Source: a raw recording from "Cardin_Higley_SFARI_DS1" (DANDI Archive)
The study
MeCP2 regulates gene expression; its loss causes Rett syndrome and its excess MECP2 duplication syndrome. The collection compares large-scale neocortical activity in awake, head-fixed control, MeCP2 knock-down and MeCP2 overexpression mice.

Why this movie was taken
It is one of many recordings, from control mouse 104 (male), an excerpt not chosen for its content. Widefield imaging of GCaMP (470 nm excitation) views the dorsal neocortex, both hemispheres, from above; each pixel pools many cells. Left: fluorescence, fixed contrast. Right: dF/F against each pixel's clip mean, from -2.7% (black) to +5.5% (white), so no change is dark grey. The authors corrected for blood flow, but changes along the midline and rear veins are likely residual blood signal; mottling is noise. 200 frames, 0.3 s apart (three raw frames averaged), 0 to 59.7 s. Lines were subsampled, the image smoothed and enlarged; no added motion or bleaching correction. Spatial scale not recorded; the picture may be rotated or mirrored. No stimulus is listed. Wheel speed in 2 s bins: running at about 4-8 s, 10-12 s and 18-24 s (fastest, 9-12 cm/s), otherwise 0. Face movement is highest (about 40-53 of 100) around these bouts, and mostly 14-39 otherwise.

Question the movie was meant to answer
How does activity vary across the neocortex over time, and does it relate to running or face movement?

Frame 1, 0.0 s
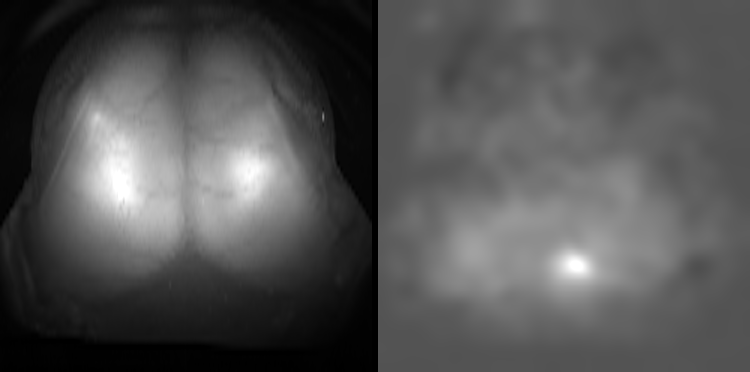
The dorsal neocortex of an awake mouse lies under the camera, its two hemispheres separated by the midline, with frontal and motor areas at the narrower end, somatosensory cortex in the middle, and visual and retrosplenial areas toward the rear, where the hemispheres diverge. When neurons fire, calcium enters and GCaMP brightens, so each pixel sums spiking and synaptic activity in many cell bodies, dendrites and axons, smoothed by the indicator's slow decay. Thalamic input, callosal links between hemispheres and neuromodulators such as acetylcholine and noradrenaline normally coordinate this activity. This control animal probes how those patterns vary with running and face movement when MeCP2 is normal.

The mouse is now stationary, seconds before its first run, and its cortex is in a mild, uneven state. Posterior cortex sits modestly above its clip mean on both sides, while frontal cortex is near or slightly below it. The bright lateral patches in raw fluorescence probably reflect expression and illumination rather than firing. One compact focus stands out at the posteromedial edge of one hemisphere. It lacks a mirror partner, unlike most spontaneous cortical activity, and lies near the large rear veins, so residual blood signal is likely, though local retrosplenial or underlying collicular activity cannot be excluded.

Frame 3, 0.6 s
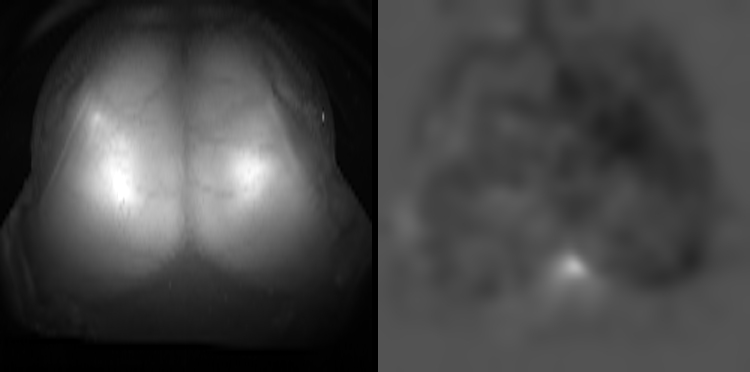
The cortex slips from its mild posterior activation into a widespread low-activity state while the mouse is still stationary. Frontal cortex dips further first, while middle and posterior areas on both sides, including a roughly paired patch in each hemisphere, stay modestly above their mean. By 0.6 s most of the cortex is near or below its mean, lowest in the frontal-to-parietal part of one hemisphere. A loss this fast and regionally staggered fits reduced population firing, with GCaMP shedding calcium over hundreds of milliseconds, and is too quick for bleaching. Shared thalamocortical and callosal drive probably waned, though the lopsided part could include imperfect blood correction.

The rear focus dims, then persists while cortex continues to fall. It now appears to lie in the notch where the hemispheres diverge, rather than on one hemisphere's edge as I said earlier. That independence and position strengthen a venous blood origin, without excluding collicular signal.

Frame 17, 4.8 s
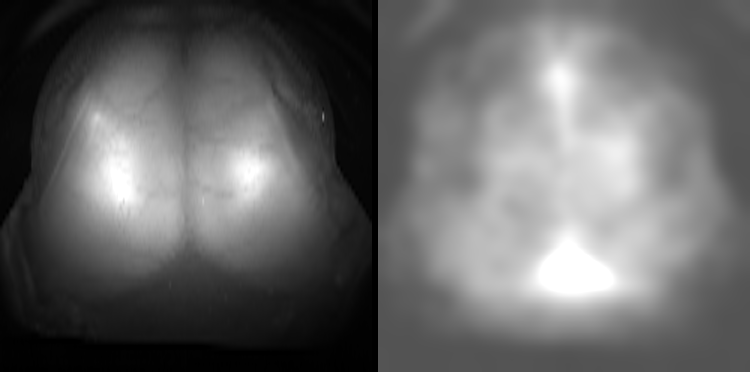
The cortex switches from a quiet state to widespread activation around the start of running. While the mouse stood still, its low state deepened, reaching about 2% below the mean in central cortex of both hemispheres and lower along the frontal midline near 2.7-3.0 s, then partly eased. At 4.2 s most areas were still below their mean; medial and retrosplenial cortex rise first at 4.5 s, and by 4.8 s both hemispheres are well above it, with medial central and parietal cortex about 3-4% up and a lateral patch on each side lagging.

So rapid and bilateral a rise fits synchronous depolarization and firing. In other mice, cortical cholinergic and noradrenergic axons brighten with whisking and walking (PMC10238096), joined by motor commands and sensory feedback; that mix is probable here. The 2 s wheel bins cannot show whether activation preceded the first step.

Delayed vessel dilation would darken fluorescence, but in GFP controls locomotion onset raises apparent fluorescence by about 1%, attributed to vessel constriction (PMC12119086), so imperfectly corrected blood signal could add to this rise without matching its size. The frontal midline and the saturated rear notch are least trustworthy. The notch now rises with cortex, weakening my earlier independence argument, and the brain shifts too little in the image plane to explain it.

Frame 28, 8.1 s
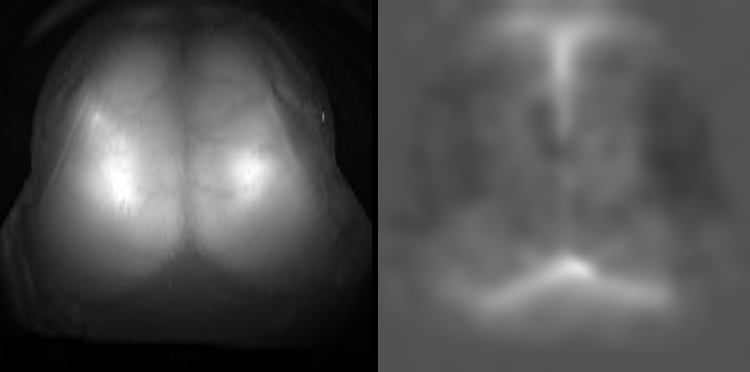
The cortex holds its activated state through most of the first run, then loses it around the time the mouse stops. Activity peaks at 5.1 s, about 4-5% above the mean in a central territory of each hemisphere and stronger on one side; by 5.4 s these stand out as paired foci while the rest declines. This pairing and position fit limb or trunk sensorimotor cortex, probably driven by motor commands, limb feedback and callosal coupling. Activation then fluctuates: lateral cortex falls close to its mean by 6.6-6.9 s, more on one side, while medial areas stay high, and a partial rebound follows at 7.5 s.

By 8.1 s most of both hemispheres is near or below the mean, lowest laterally. A collapse within 0.6 s suggests firing fell abruptly as movement-related drive ended, with GCaMP's decay setting much of the pace. A delayed blood-volume increase could deepen the dip if imperfectly corrected.

The frontal midline and a band along the rear cortical margin stay bright as cortex falls. This restores some of the independence I doubted at 4.8 s and favours residual venous signal at these edges.

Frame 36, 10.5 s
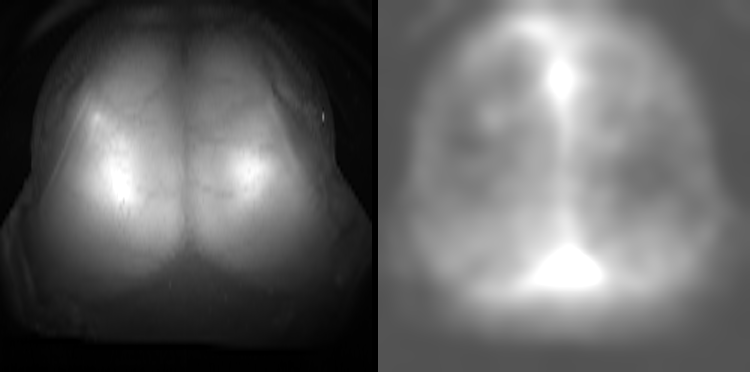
The cortex passes from its post-run trough into a second activation, after one brief rise at rest. At 8.4-8.7 s both hemispheres sit modestly below their mean, deepest, at about -1.5%, in a roughly paired central territory, probably somatosensory cortex losing limb and whisker feedback; this lasts longest on one side, to 9.0 s. At 9.3 s most of the cortex climbs about 1% above its mean, strongest medially and posteriorly, although no running is recorded, then returns to the mean by 9.9 s. A passing arousal change or posture adjustment could drive it. At 10.2 s paired posterior patches, probably visual cortex, rise while central-lateral cortex stays at its mean, so visual areas can activate separately from somatosensory ones. The 2 s wheel bins cannot place this before or after the second run's first step.

By 10.5 s activation spreads across both hemispheres, still weakest central-laterally, consistent with renewed movement-related drive. The midline and rear notch saturate within 0.3 s and the cortical rim brightens too. That is fast for venous volume alone, but the in-plane brain shift is too small to account for it. The notch is dim, so small additions of scattered cortical light, blood signal or a focus change read as large percentages there.

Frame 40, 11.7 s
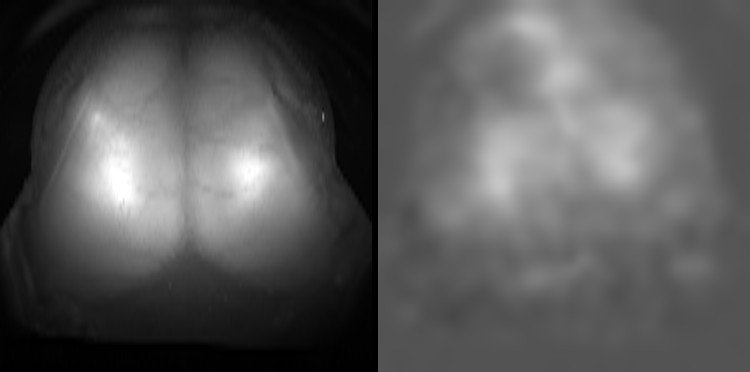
The cortex moves from a near-global activation to a more selective one centred on paired sensorimotor territory. At 10.8 s the rise peaks in posterior cortex with both hemispheres engaged. At 11.1-11.4 s a central focus in each hemisphere is still climbing, to nearly 4% above the mean, as posterior cortex declines; these are probably limb sensorimotor cortex as in the first run. By 11.7 s the foci have spread rearward, perhaps into trunk or parietal cortex, and remain about 3% above their mean while posterior cortex falls back close to its own.

Across this bout activity thus shifts from posterior areas, to everywhere, to central areas. One probable account is a brief arousal-related drive that fades while motor commands and limb feedback sustain the central neurons. The 2 s wheel bin cannot show whether the mouse is still running.

The rear notch loses its saturation within about a second and the midline fades with it, while the foci barely change. Because the foci outlast that fall, they are better evidence of neural activity than the global peak, which residual blood signal may have inflated.

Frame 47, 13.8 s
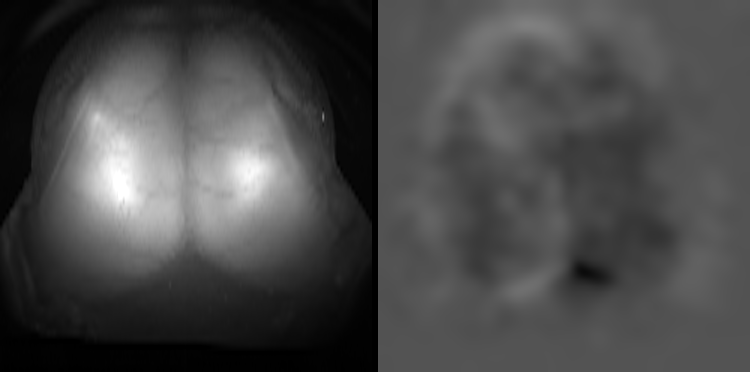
The central sensorimotor territory loses its activation, and the cortex enters a second post-run trough. The paired foci persist at 12.0 s, weaken by 12.3 s and are gone by 12.6 s, close to when the wheel bins place the end of running. Their loss within about 0.6 s suggests that neuronal firing fell as motor commands and limb feedback stopped, with GCaMP's decay slowing the visible decline.

By 13.2-13.5 s central and posterior cortex of both hemispheres lies up to about 0.9% below its mean, darkest around the former foci, while frontal cortex rises about 1% above its mean, more on one side. By 13.8 s that frontal rise is fading and posterior cortex has sunk slightly further, so the cortex has not begun to recover. A similar trough followed the first run, so the pattern recurs. Reduced arousal drive or inhibition could explain it, but delayed, imperfectly corrected blood flow into the recently active tissue is also plausible.

At 13.8 s the rear notch shows adjacent bright and dark margins. The dark one appears within 0.3 s, as a slight sideways displacement of a vessel would produce, but vascular signal is also possible.

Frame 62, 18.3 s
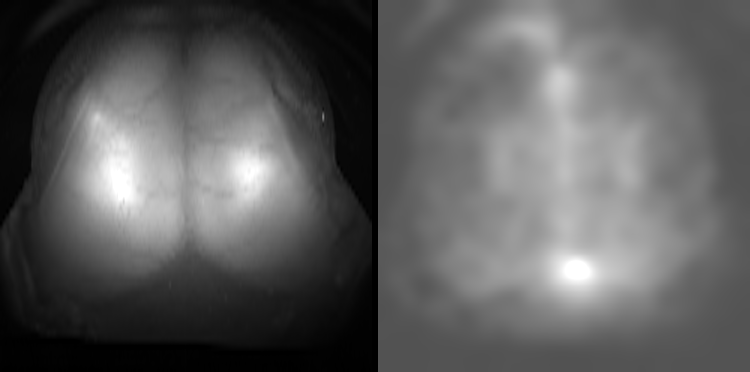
The cortex deepens its trough and stays low for about three more seconds, then activates strongly as the third and fastest run begins. From 14.4 to 16.8 s the deficit fluctuates but is repeatedly deepest, at about -1.0 to -1.5%, in a central focus in each hemisphere, with frontal cortex spared. This outlasts GCaMP's decay, so it reflects sustained low firing while the mouse stands still, perhaps deepened by imperfectly corrected blood flow.

At 17.4 s most of the cortex rises briefly, about 0.6% above its mean and strongest near the central midline, although wheel speed is zero until the 18 s bin. By 17.7 s it has fallen back to its mean, so this is a short bump at rest, perhaps from arousal or a small movement, and not a sustained preparation for running.

The lasting rise starts at about 18.0 s, within the first running bin, so the 2 s wheel record cannot order it against the first step. By 18.3 s activation is widespread, with paired bright foci approximately where the trough was deepest, fitting sensorimotor neurons that follow movement state. The notch has now saturated and the midline brightened, so residual blood signal may inflate this later phase.

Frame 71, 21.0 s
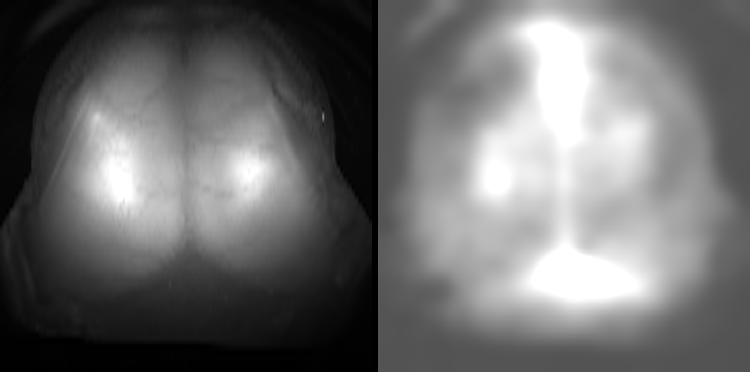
The cortex runs through two surges of activation within the third run, with a partial relapse between them. By 18.6-19.2 s both hemispheres are well above their mean, led by the paired central foci, probably limb sensorimotor neurons. Activation then wanes. By 20.4 s lateral and frontal areas are near or below their mean, while central-medial cortex stays about 2-3% up, repeating the lateral drop of the first run. Sustained motor drive and limb feedback could hold the central neurons up while broader arousal drive fluctuates, though 2 s wheel bins could hide a brief change in stride.

By 21.0 s a stronger surge engages both hemispheres. The stronger focus has switched sides since 19.2 s, perhaps reflecting uneven limb feedback. The frontal midline and rear notch also saturate broadly, so residual blood signal may inflate this peak. The foci overlie the brightest raw patches, so higher indicator expression may exaggerate them, a caution missing from my earlier notes.

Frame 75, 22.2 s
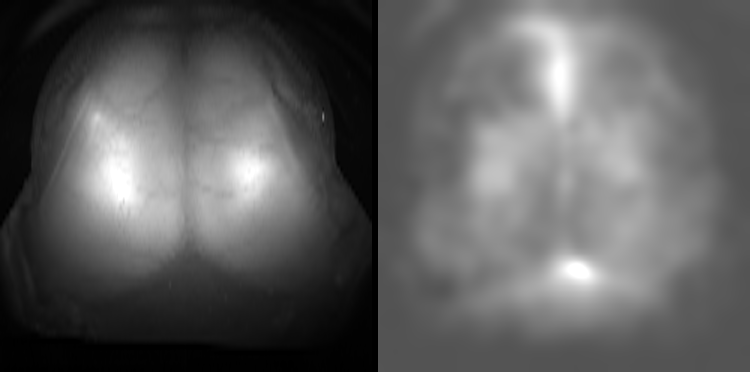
The sensorimotor cortex drives this second surge to its peak, then loses about two fifths of it by 22.2 s, although the wheel bins still place the mouse in its third run. At 21.3 s the central focus in each hemisphere strengthens and spreads forward while the saturated areas of the frontal midline and rear notch begin to shrink, so the extra rise is better explained by neural firing than by residual blood signal.

By 21.6 s the focus on the stronger side resolves into front and rear lobes, perhaps forelimb and hindlimb or trunk neurons, while the other forms an arc toward the midline. That arc extends beyond the brightest raw patch, so uneven expression alone does not explain the pattern.

Posterior-medial cortex falls first; the stronger focus outlasts its partner at 21.9 s, then drops from nearly 5% to about 3% within 0.3 s. Most cortex stays about 1-2% above its mean, unlike the post-run troughs. Phasic arousal or motor drive has probably waned, though a slowing stride is possible. The shrinking midline and notch signals suggest that residual blood signal contributes to the decline.

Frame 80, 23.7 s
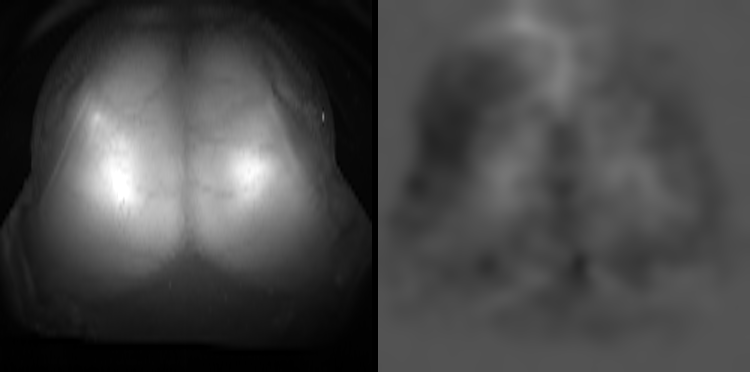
The cortex makes one last, smaller sensorimotor surge, then loses its activation as the third run nears its end. From 22.5 s, lateral cortex on one side drops to about its mean, with a strip slightly below it, while the central focus of that same hemisphere strengthens to 3.6% at 22.8-23.1 s. Its partner dips at 22.8 s and rises only at 23.1 s. This split argues against a uniform arousal signal: limb neurons are probably still driven by stepping, unequally on the two sides, while lateral face or whisker cortex loses input or is suppressed.

At 23.4 s the rear notch swings from saturated to below its mean within 0.3 s and the frontal midline fades. The in-plane brain shift is too small to cause a swing of this size; an abrupt blood-signal or focus change, perhaps as posture changes, remains possible. The stronger focus survives that swing, supporting a neural origin.

By 23.7 s most cortex is near or below its mean, the foci reduced to faint remnants and the lateral deficit deepest. Drive has probably waned as the mouse slows or stops, though the wheel bin runs to 24 s and cannot time it. Because the decline spans the notch's swing, its exact size is uncertain.

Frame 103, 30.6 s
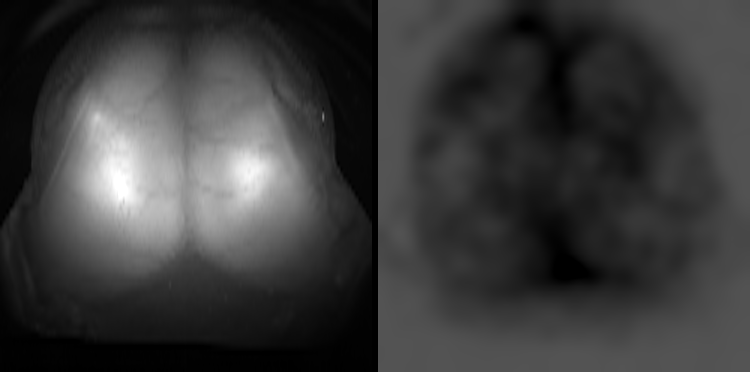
The cortex enters its third post-run trough, then begins rapid regional and widespread fluctuations while the mouse stands still. By 24.9 s central and posterior cortex lies well below its mean on both sides, with frontal cortex relatively spared, as after the second run. The deficit eases by 26.1 s and at 27.0 s is concentrated in a central focus in each hemisphere, stronger on one side. This again fits sensorimotor neurons losing motor commands and limb feedback, perhaps with delayed blood flow deepening the dip.

Activity is low again across central and posterior cortex at 27.9 s. At 28.5-29.1 s a patch of anterolateral frontal cortex then lights up in each hemisphere, peaking at 28.8 s at up to about 1% and stronger on one side, while central cortex is still about 1.5% below its mean. These are probably premotor or orofacial motor neurons, engaged separately from the limb territory. At 29.4 s both hemispheres return to about their mean, and by 29.7 s the rise has moved to a central focus in each hemisphere as frontal cortex falls. Almost everything then drops by 30.6 s. Without running, such sequences probably reflect internally generated activity on top of changing arousal and shared thalamocortical drive; small unrecorded movements could contribute.

The rear notch stays dark from 24.6 s on, even during the 29.4 s recovery, so sustained venous signal is likely there.

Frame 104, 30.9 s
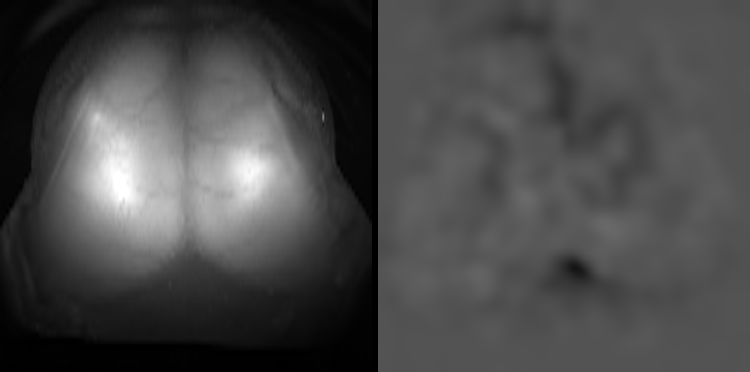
The cortex recovers from its widespread low state in a single 0.3 s step, while the mouse still stands motionless. Frontal, central and posterior areas of both hemispheres rise together by about 1.5% to their clip mean without overshooting, so this looks like the end of a brief lull rather than a run-type activation. GCaMP can brighten this quickly when many neurons resume firing together, and shared thalamocortical or neuromodulatory drive probably returned. So fast a reversal further weakens delayed blood flow as its cause. A rise this uniform, also reaching the midline, could instead include a brief illumination or correction error.

Recovery is weakest in curved bands around the central sensorimotor territory, most clearly in one hemisphere, where they partly surround a focus near its mean. Neurons there may re-engage unevenly, though the difference is close to the mottling. The frontal midline and a shrunken rear notch remain low, consistent with residual venous signal.

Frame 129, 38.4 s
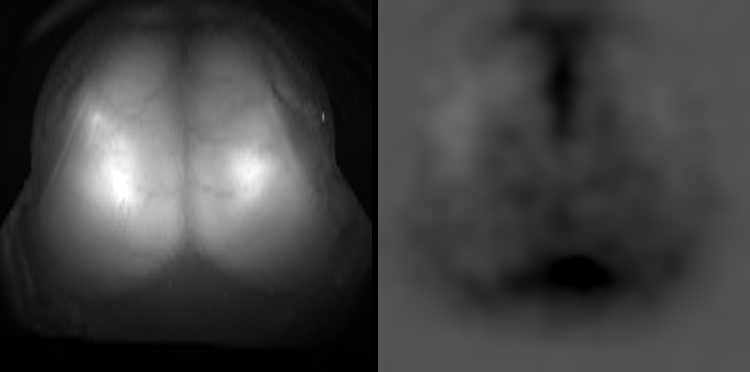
The stationary cortex alternates between anterolateral frontal and central sensorimotor activity, without reaching the size of a run-type activation. At 31.2-31.5 s paired anterolateral frontal patches rise while central cortex sinks; by 32.1 s both hemispheres are about 1% below their mean, deepest in one central focus. They return to the mean at 33.0 s, with slight central rises, and dip again at 33.9 s. At 35.1-35.7 s the anterolateral patches return more strongly, about 1.5% above the mean at 35.4 s, again with central cortex low. About a second later, at 36.6 s, a central focus rises in each hemisphere, to about 2% in one, and fades by 37.2 s.

Anterolateral and limb networks are thus engaged in turn. The frontal patches probably hold premotor or orofacial motor neurons; tongue, jaw and whisker motor areas lie there in other mice (PMC8285666). Face movement is low in the 34-36 s bin, so large facial movement is an unlikely driver. Internally generated drive is more probable, and uneven indicator expression may exaggerate the central foci.

At 38.4 s a weak anterolateral patch, mainly in one hemisphere, sits slightly above its mean while central and posterior cortex are low. The rear notch and frontal midline fluctuate but stay mostly dark from 35.7 s, suiting venous blood signal, so part of the posterior deficit may be vascular.

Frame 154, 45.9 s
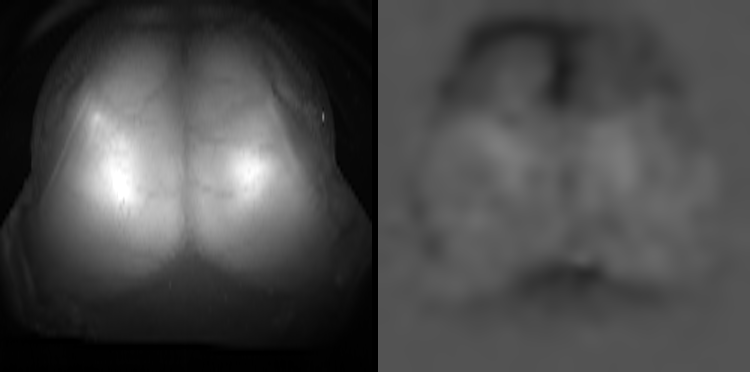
The resting cortex moves through several regional activations, separated by a broad dip, without reaching a run-type state. At 39.6 s a patch in the central-to-posterior part of one hemisphere rises without a clear partner; by 40.8 s both hemispheres are slightly above their mean. At 42.0-42.3 s paired bands along anterolateral to lateral cortex stand out, more than 1% above the mean, while central-medial cortex is lower. These are probably premotor, face and whisker sensorimotor neurons, engaged separately from the limb territory that dominates running. Face movement averages near its lowest in this bin (16 of 100), so this probably is not driven by a large facial movement.

Activity then falls through 43.5 s to a broad low at 44.4 s, probably as shared arousal drive wanes. At 45.0 s the anterolateral frontal patches briefly light up again, stronger on one side, while the rest stays low. By 45.9 s they have given way to a medial-central patch in each hemisphere, modestly raised, with frontal cortex low. This order, frontal first and central about a second later, repeats that of 28.8-29.7 and 35.4-36.6 s.

The midline and rear notch darken strongly with the dip, and the notch largely clears between 45.3 and 45.9 s. This is fast for venous volume alone, but in-plane brain shift is too small to explain it; residual blood signal may still exaggerate both dip and recovery.

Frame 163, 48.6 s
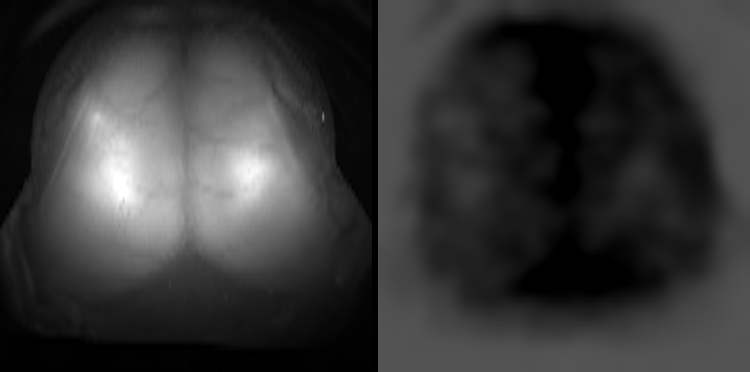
The resting cortex dips, recovers, produces a brief one-sided activation, then falls into its deepest low so far. The medial-central patches fade by 46.2 s and most cortex is below its mean at 46.8 s, with lateral margins spared, before easing back toward the mean by 47.4-47.7 s.

A lateral-central territory in one hemisphere then rises, sharpening by 48.0 s into a compact focus, about 2% above its mean, with only a faint, more anterior rise opposite. These are probably forelimb or whisker somatosensory neurons responding to a small one-sided movement or touch, or firing spontaneously. The focus overlies that hemisphere's brightest raw patch, but the other side's brighter patch stays quiet, so expression alone cannot explain it.

By 48.6 s nearly all cortex has dropped, to about 1.9% below the mean, leaving a weak remnant of the focus, as GCaMP decay would. Shared drive probably fell, but the whole midline, notch and cortical rim darken too, so residual blood signal probably deepens this low. Face movement in these bins is moderately raised for rest, so more face movement does not always mean a brighter cortex.

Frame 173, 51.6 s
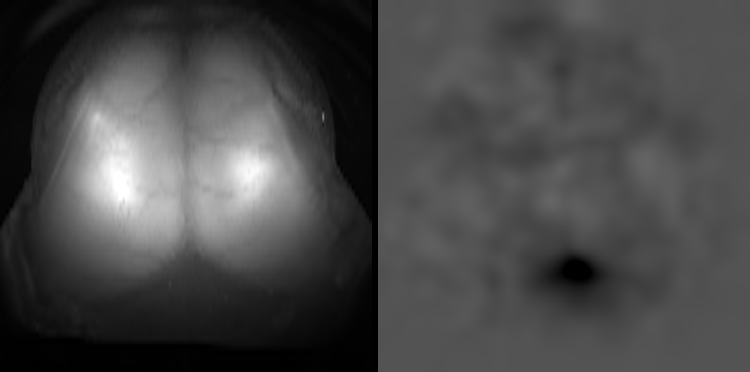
The resting cortex climbs partly out of its deep low, dips again in sensorimotor territory, then returns to about its mean. By 49.8 s both hemispheres have recovered more than half of the loss, and the midline and notch darkening shrinks with them. That shared clearing supports the earlier suspicion that blood signal deepened the 48.6 s low.

At 50.1-50.4 s a low spot appears in each central sensorimotor area, about 1.8-2% below its mean, and by 51.0 s these have joined broader dark bands. The pairing suggests that limb neurons on both sides briefly lose shared thalamocortical or arousal drive. The notch darkens in the same step as the dip begins, so residual blood signal may exaggerate it from the start; it cannot easily produce compact paired spots away from the midline.

By 51.6 s activity is near the mean almost everywhere, with a faint one-sided lateral-central rise close to the mottling. Such rapid recovery fits neurons resuming firing together. Only the notch stays strongly dark, probably through vascular signal.

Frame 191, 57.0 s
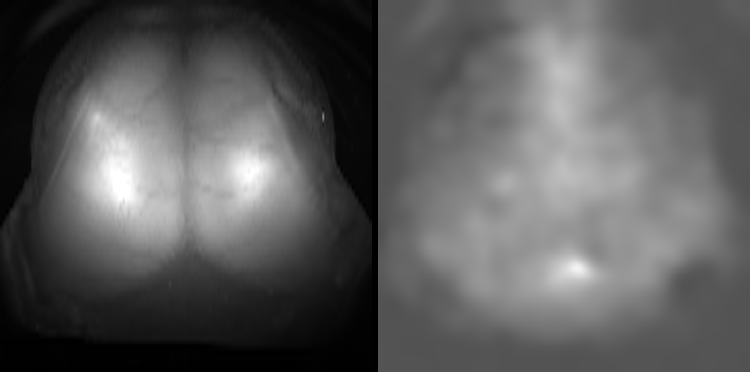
The cortex swings between two rises and two lows, then enters a widespread activation by 57.0 s, the strongest since the third run, although the wheel records no running. At 51.9 s central-to-posterior cortex rises about 1% on both sides while frontal cortex stays low. After a dip at 52.5 s most of both hemispheres rises up to about 1% above the mean at 53.1-54.0 s, with central foci at 54.0 s; face movement is at its highest since the last run in this bin. From 54.3 s activity falls and stays about 1.5% below the mean; paired low areas in central sensorimotor cortex at 56.1 s suggest limb neurons again lose shared drive.

Between 56.4 and 57.0 s nearly all areas rise above their mean, highest along the frontal midline and medial-central cortex, with anterolateral cortex on one side lagging. The paired limb foci do not dominate as they did during runs. Face movement is again raised in this bin, so an arousal surge, posture change or face movement is more likely than stepping.

The size of this swing is uncertain. The midline and rear margin darken at 52.5 s, brighten at 53.4 s and darken again by 56.1 s, tracing vessels and edges as residual blood signal would. The notch also flips to bright at 56.7 s, so a bright notch does not require running.

